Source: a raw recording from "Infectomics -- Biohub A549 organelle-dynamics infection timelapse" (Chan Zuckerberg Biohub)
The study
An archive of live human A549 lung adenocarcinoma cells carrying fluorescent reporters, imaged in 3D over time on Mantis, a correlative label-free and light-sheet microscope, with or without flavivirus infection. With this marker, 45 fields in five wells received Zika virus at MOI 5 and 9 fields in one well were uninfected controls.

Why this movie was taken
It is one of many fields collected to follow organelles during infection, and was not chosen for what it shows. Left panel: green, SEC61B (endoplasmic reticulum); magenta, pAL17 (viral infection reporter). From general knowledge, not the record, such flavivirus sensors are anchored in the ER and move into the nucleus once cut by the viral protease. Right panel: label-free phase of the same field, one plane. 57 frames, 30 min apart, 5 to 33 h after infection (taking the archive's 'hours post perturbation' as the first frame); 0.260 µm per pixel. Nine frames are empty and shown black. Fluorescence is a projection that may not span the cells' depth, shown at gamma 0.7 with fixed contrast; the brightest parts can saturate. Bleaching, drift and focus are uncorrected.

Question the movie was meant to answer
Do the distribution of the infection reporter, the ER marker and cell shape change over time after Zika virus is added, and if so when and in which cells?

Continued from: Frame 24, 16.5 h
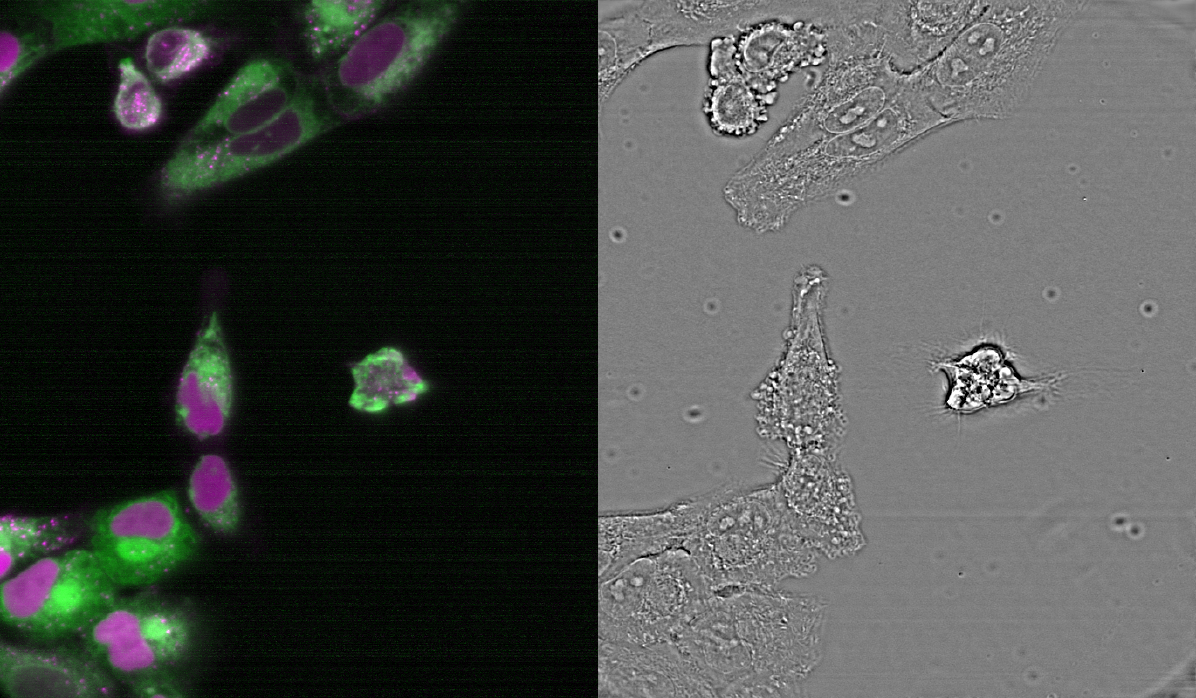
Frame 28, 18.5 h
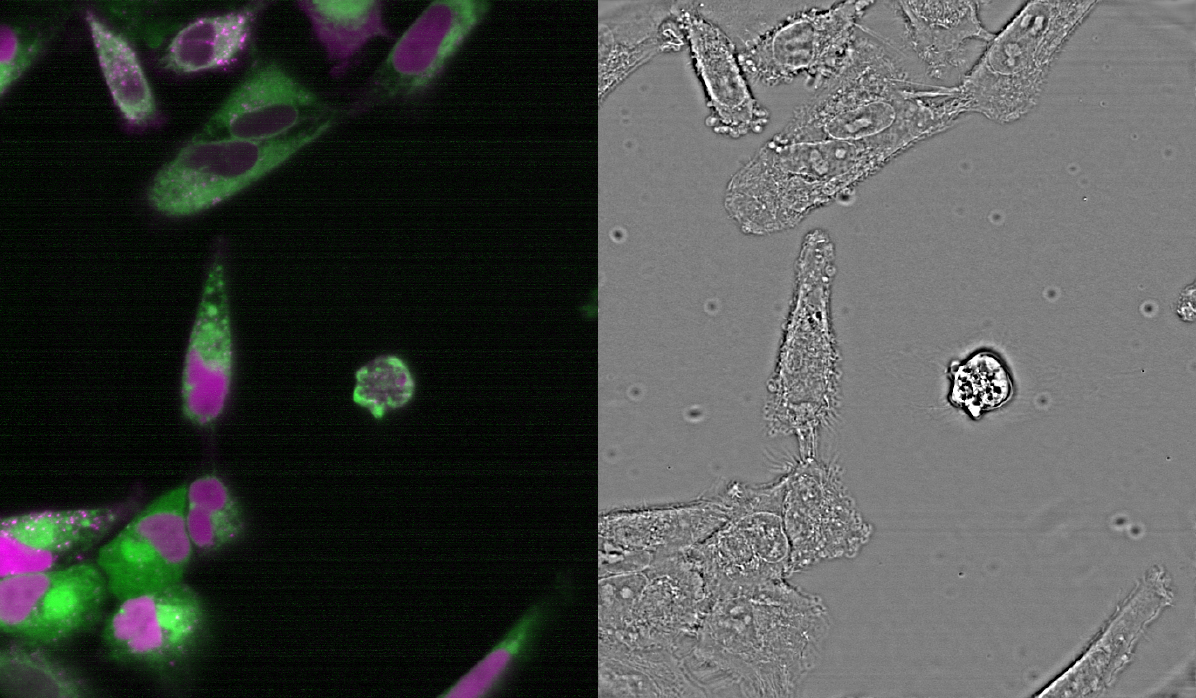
The small pair has finally readhered. Both bodies elongate from 17.0 h and are flattened by 18.5 h, each around a SEC61B-outlined nucleus, although some edge blebs remain. That settles them as live daughters and corrects my reading of lasting failure to spread: readhesion was only very slow. Their sensor stays largely cytoplasmic and punctate, so recovery brought no clear relocation.

The elongated cell's daughters pull apart but stay joined by a thin stalk, either an unsevered cytokinetic bridge or a contact tether. The upper daughter lengthens and regains ER beads along its process. In the lower daughter, the nucleus goes from oval to dumbbell-shaped beside an ER patch by 17.5 h. It holds its sensor throughout, so the envelope is probably squeezed, perhaps by dense ER or cytoskeleton, without opening.

The lower cluster's ER masses persist, and one neighbour's nucleus now curves around its mass; these nuclei hold three to five times the sensor of their cytoplasm. Relocation also reaches the upper group late: the cell at its outer edge, dim at 14 h, now holds more sensor in its nucleus than around it. Beside it, a cell partly outside the field spreads sensor beyond its ER at 17.5-18.5 h with retraction fibres exposed, perhaps a mitotic release. The compact pair's nuclei remain dim. The shrunken cell has lost its retraction fibres and does not recover, strengthening the death reading.

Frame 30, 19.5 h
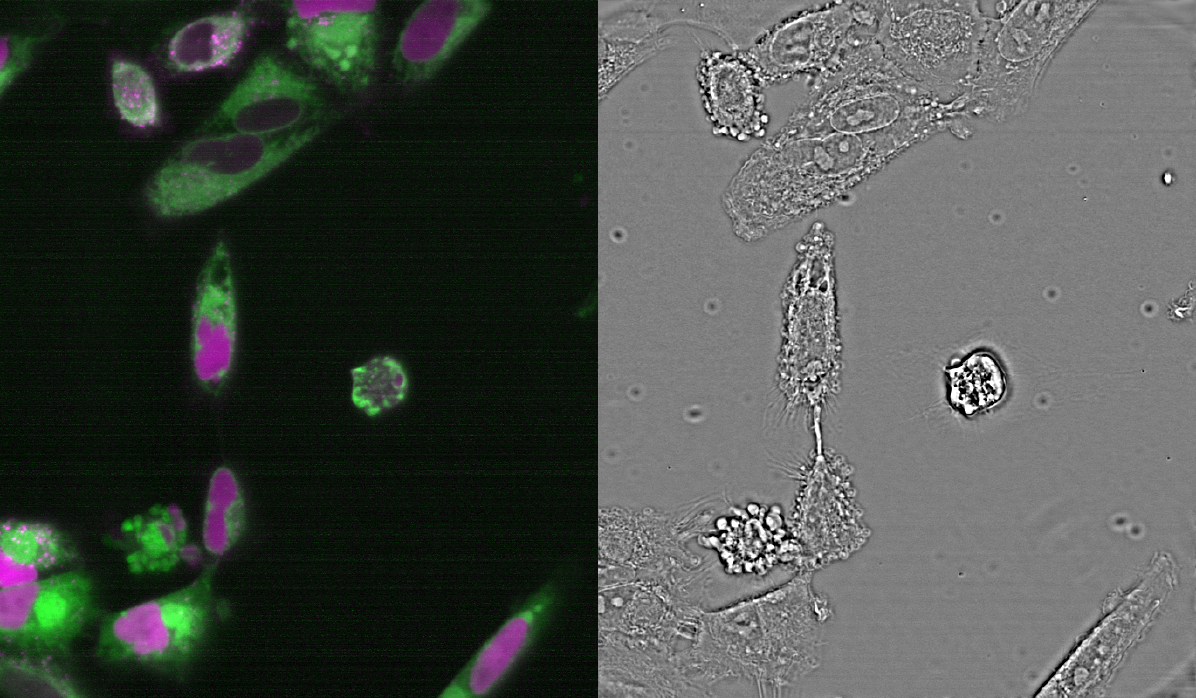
A lower-cluster cell that had wrapped its nucleus around a dense ER mass probably dies by apoptosis. At 19.0 h it is still spread with an intact nuclear outline. By 19.5 h it is a detached, densely blebbed ball with SEC61B packed into the blebs and its nuclear sensor reduced to small separate pieces. Caspase-driven contraction and nuclear breakup would fit so abrupt a collapse. This is the first death here in a cell with a persistent ER mass. It is the former clump-bearing neighbour, whose nucleus had been filling with sensor for more than ten hours, so nuclear accumulation, ER condensation and death occurred in that order in one cell. That strengthens the link to infection, although neighbours with similar masses and nuclei survive.

As it collapses, the neighbouring cells reshape: the lower daughter's dumbbell nucleus stretches into a rod, probably because crowding is relieved. The upper daughter develops SEC61B-bordered vacuoles in its process, possibly swollen ER or endosomes, while the stalk persists.

One of the small pair shortens and blebs again, so its readhesion was not stable, as I had concluded. At the upper margin a cell with globular ER now shows a very sensor-rich nucleus. The compact pair's nuclei remain dim.

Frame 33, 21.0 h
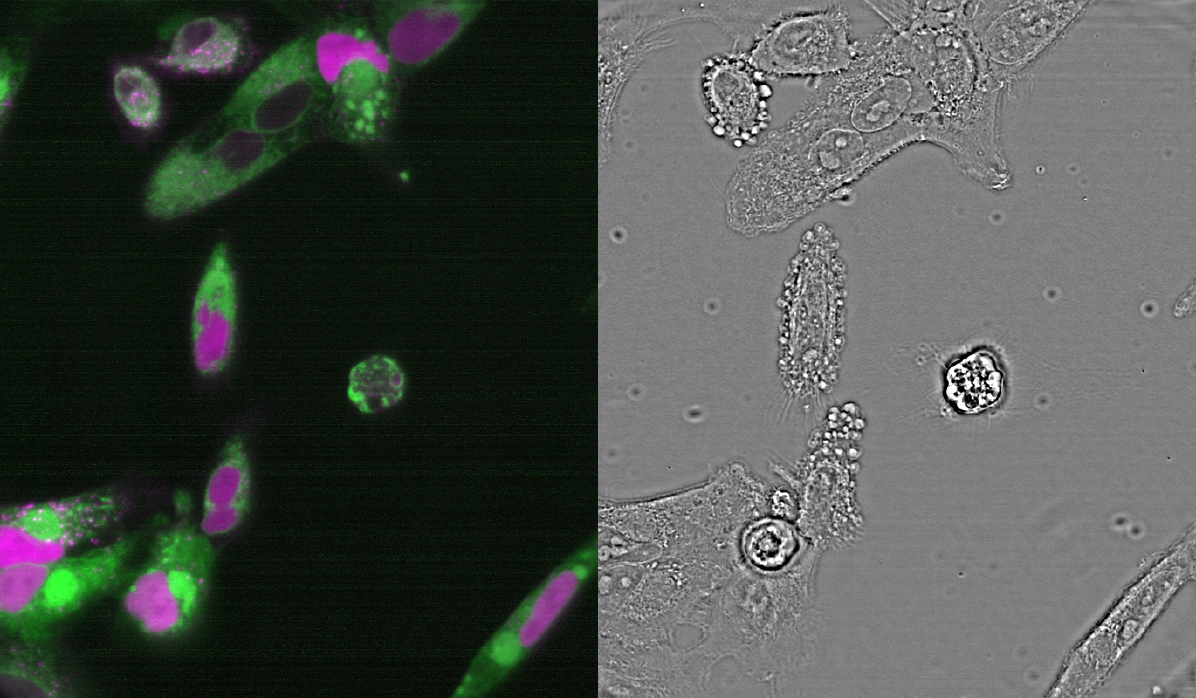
The dying lower-cluster cell completes its collapse as its neighbours take over its space. Its blebs pull in by 20.0 h, and by 20.5 h it is a smooth, round, phase-dense body. By 21.0 h most of its distinct SEC61B and sensor signal has gone, leaving a small fragment alongside, consistent with late apoptosis and lost membrane integrity. Neighbouring margins spread around it; engulfment is possible, but overlap would look the same.

The daughters' stalk thins to strands by 20.0 h and is gone by 20.5 h, through abscission or tether rupture. The lower daughter then contracts and blebs. Its nucleus regains a tight waist without losing sensor, so my idea that relieved crowding had straightened it is weakened. The upper daughter's vacuoles disappear by 20.5 h, so that swelling was reversible.

In the upper group, a strongly sensor-rich nucleus caps a globular ER mass, and the lower-edge cell also shows a dense ER focus. Such masses now appear in several cells whose nuclei hold about four times or more the sensor of their cytoplasm, whereas the compact upper pair keeps dim nuclei and diffuse ER. Because the sensor is concentrated in the nucleus and not merely abundant, high reporter expression alone explains this association poorly; infection fits it better.

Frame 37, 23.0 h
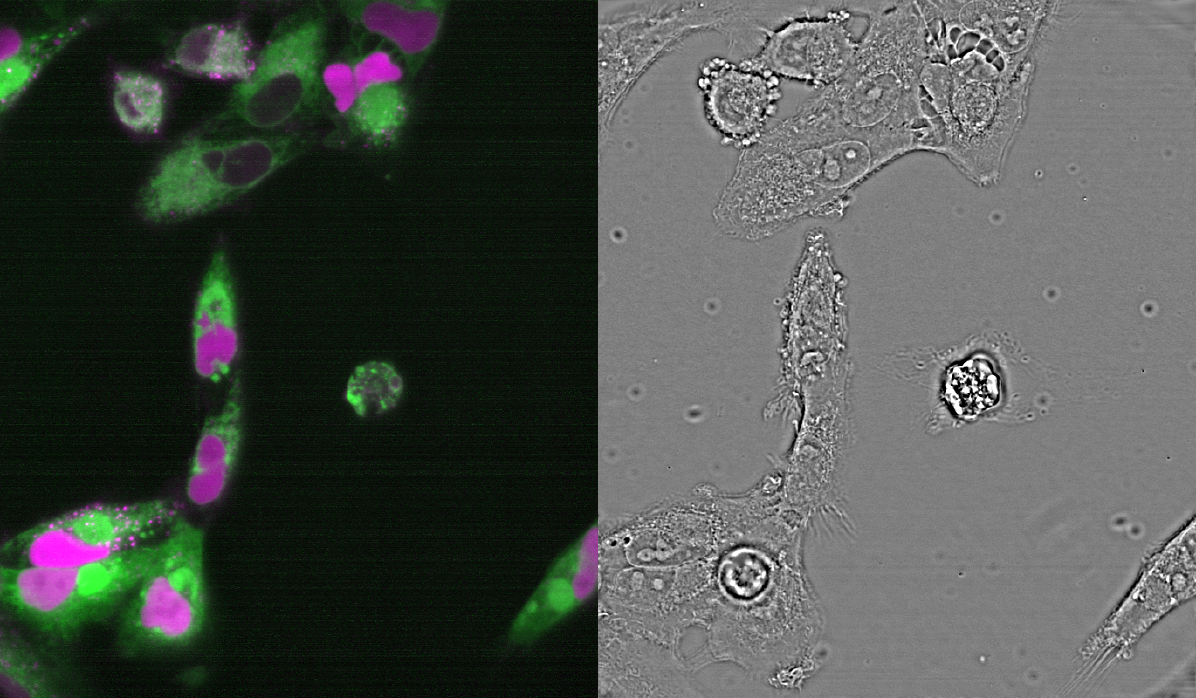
The cells with dense ER masses are holding them while their nuclei keep yielding around them. In the lower cluster the rounded SEC61B masses stay beside dented nuclei for two hours, even as one cell extends a long process by 22.0 h and then withdraws it. In the upper group, the sensor-rich nucleus capping the globular ER mass deepens from a cap into two lobes by 23.0 h, still full of sensor. The envelope is therefore probably being indented without rupture. Phase-dark gaps open along this cell's borders from 21.5 h, suggesting contraction away from its neighbours.

The daughters touch again by 22.0 h, and their blebbing subsides as they elongate, so the lower one's contraction was reversible. Its nuclear waist persists.

The dead body is carried inward with the cluster, compatible with engulfment or simple attachment.

The compact upper pair's nuclei stay dim, and their ER now splits into two territories, so they may belong to two adjoining cells. By contrast, the lower-cluster nuclei and the lobed one hold roughly four to seven times the sensor of their cytoplasm, so the field has separated into cells with relocated sensor and cells without.

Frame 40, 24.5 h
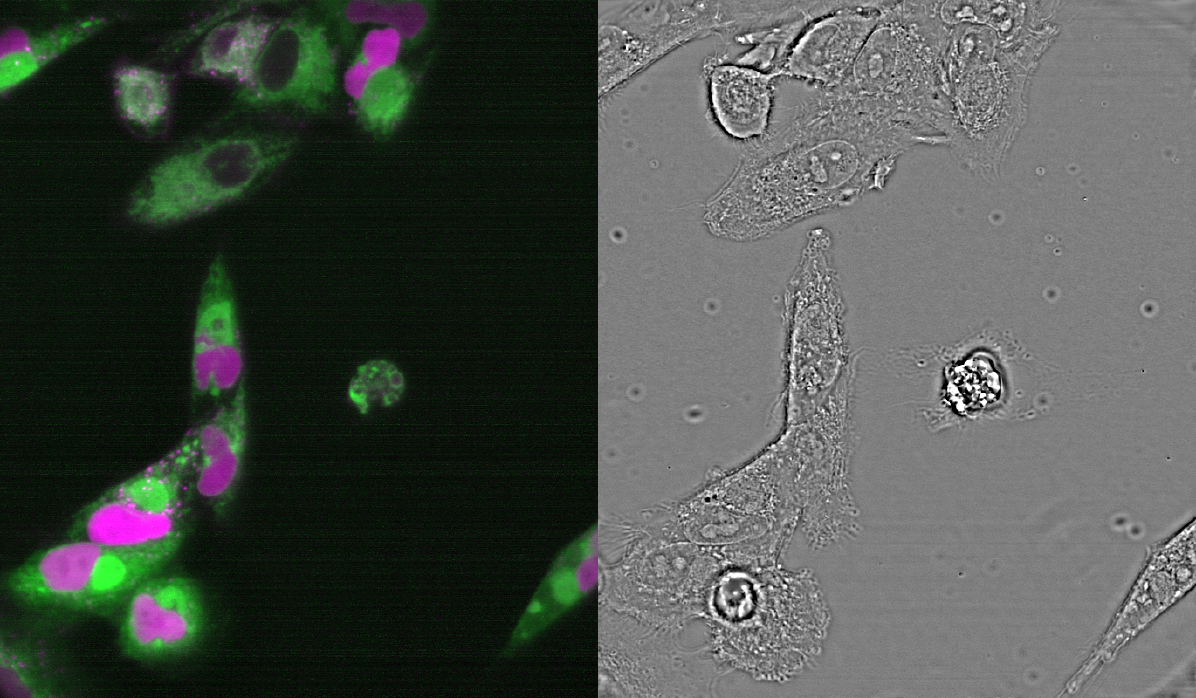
The ER masses behave as stable bodies that travel with the nucleus. As the punctate lower-cluster cell migrates toward the daughters, its rounded SEC61B mass, sensor-rich nucleus and surrounding puncta advance together, meeting the lower daughter by 24.0 h. A juxtanuclear centre organised by microtubules could explain this. The cell beneath keeps its still denser mass.

The upper daughter now consolidates a ring-like ER mass with a dark core, while ER beads notch its nucleus from the other side. Zika replication compartments in other human cells are toroidal ER bodies beside the nucleus with the centrosome in the core (PMC13517270), and this shape resembles them, though no viral marker is shown. In its sister, the nuclear waist relaxes at 23.5 h, pinches around SEC61B at 24.0 h and eases by 24.5 h, so the deformation is dynamic, with nuclear sensor retained.

The small pair's dense blebbing stops by 24.0 h, and the upper group's border gaps close, so both were reversible. The compact upper pair is now clearly two cells with separating ER territories. Their nuclei stay dimmer than the cytoplasm, like those of uninfected fields, so these two show no cleavage while the mass-bearing cells keep strongly filled nuclei.

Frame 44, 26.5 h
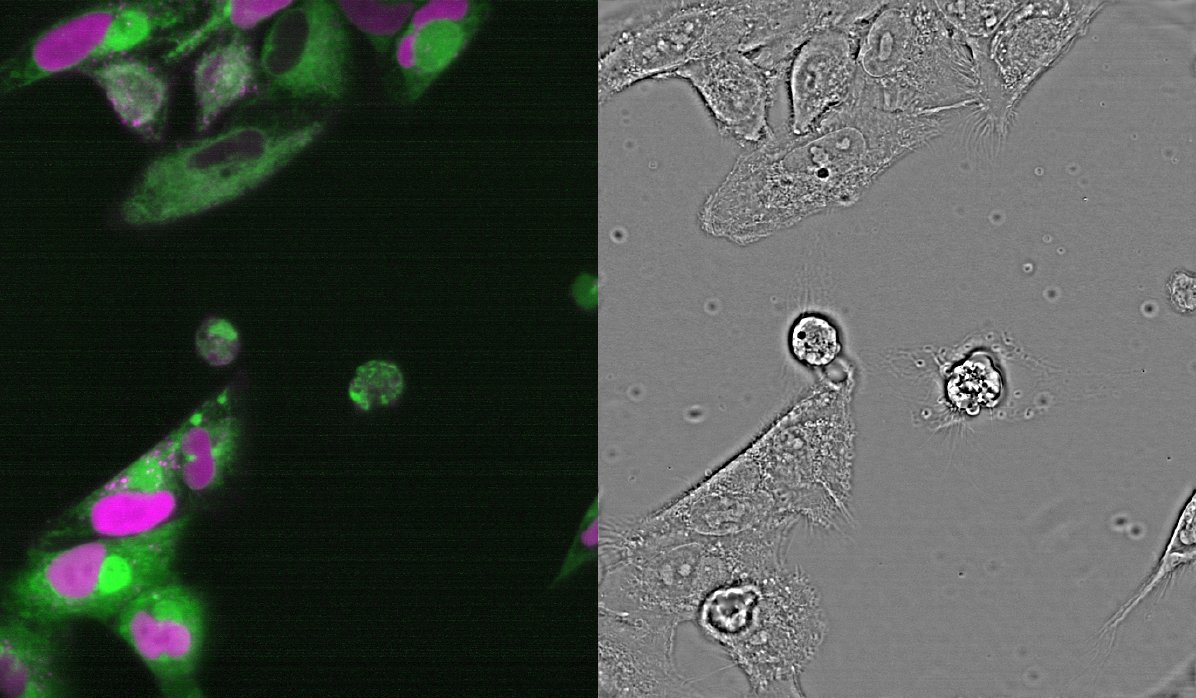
The upper daughter collapses, probably entering apoptosis, soon after consolidating its ring-like ER mass. By 25.0 h it has pulled back from its long process, leaving retraction fibres. Its nuclear sensor has shrunk to a small body with some signal in the adjoining cytoplasm, suggesting nuclear condensation and leakage. It is densely blebbed at 25.5 h and a smooth ball by 26.5 h, with SEC61B packed into a cap and only faint sensor left, much like the earlier lower-cluster death.

This is the second collapse of a cell with a dense ER mass, so the link between ER reorganisation and death strengthens. Its mother's nucleus filled with sensor before dividing and its own stayed full, so sensor relocation came long before. Infection explains that sequence most simply; ER stress could be the step that kills. The sister survives with a waisted, sensor-filled nucleus and larger ER beads at its tip; the lower-cluster masses persist.

The large dim-nucleus cell stays spread with mostly diffuse ER, while the small pair flatten again, their sensor still mostly cytoplasmic. Neither shows relocation, and neither has died.

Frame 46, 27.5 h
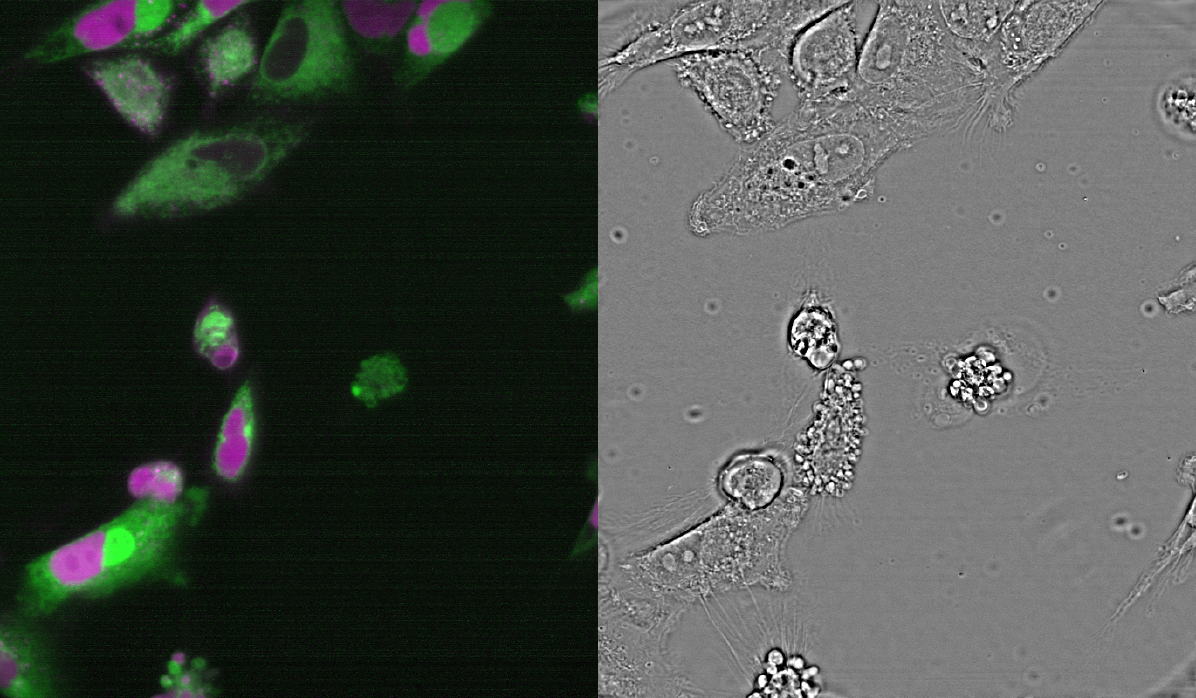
The lower cluster breaks apart as several sensor-rich cells contract within an hour. The punctate cell, which carried a rounded ER mass, draws in its margins at 27.0 h with its nucleus intact and holding several times the sensor of its cytoplasm. By 27.5 h it is a small round body with dimmer sensor in two lobes and little SEC61B, more like death than mitosis. The lower-edge cell is still spread at 27.0 h, then collapses into blebs holding separate SEC61B and sensor pieces, probably apoptosis.

The lower daughter detaches and blebs densely, but its waisted nucleus keeps its sensor; it recovered from blebbing before, so its fate is open. The cell with the densest ER mass stays flat, so a mass alone does not set the time of death. Shared infection or lost neighbour adhesion could explain the clustering.

The spindle cell's long-dead body throws out a clear balloon at 27.0 h and its SEC61B signal drops, consistent with membrane rupture (secondary necrosis) about 12 h after it collapsed. The upper daughter's ball instead elongates, with layered SEC61B and a distinct sensor-filled compartment, so its membranes still hold. The large dim-nucleus cell gains phase-dark vacuoles or droplets, while its nucleus stays dim.

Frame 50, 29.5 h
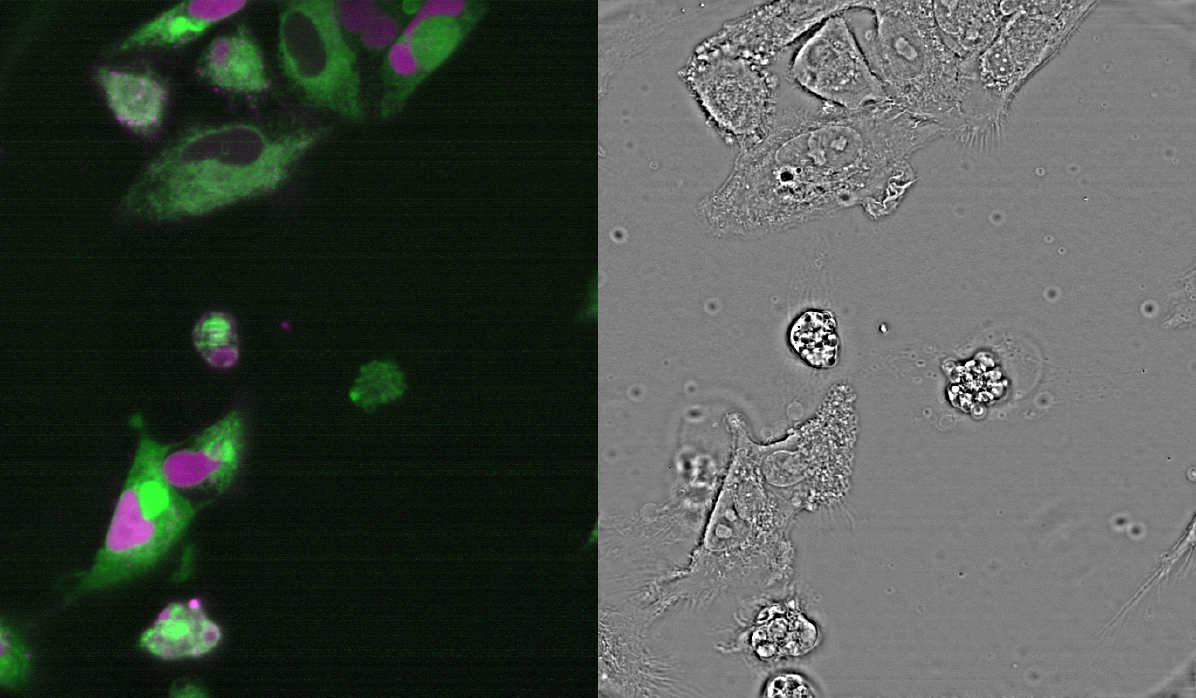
The lower cluster resolves into one death and one recovery. The punctate cell loses most of its sensor by 28.0 h and sheds small sensor-bearing fragments, and by 29.5 h its remains appear only as an out-of-focus body in phase. This supports death and detachment over mitosis. The lower-edge cell's blebs shrink into a lumpy body with separate SEC61B and sensor pieces, as in late apoptosis.

The lower daughter instead moves its nucleus toward the dense-mass cell at 29.0 h, then flattens against it by 29.5 h. Its nucleus becomes oval, still full of sensor, with ER gathered behind, so both blebbing and waist were reversible. That neighbour narrows and extends toward it, while its ER mass dents the nucleus more deeply, favouring a stiff inclusion over imminent death.

The upper daughter's ball stays shrunken, making recovery unlikely. One of the small pair gains a distinct sensor-rich patch, perhaps nuclear; a single frame cannot establish cleavage. The large cell's nucleus stays dim as its vacuoles become fewer.

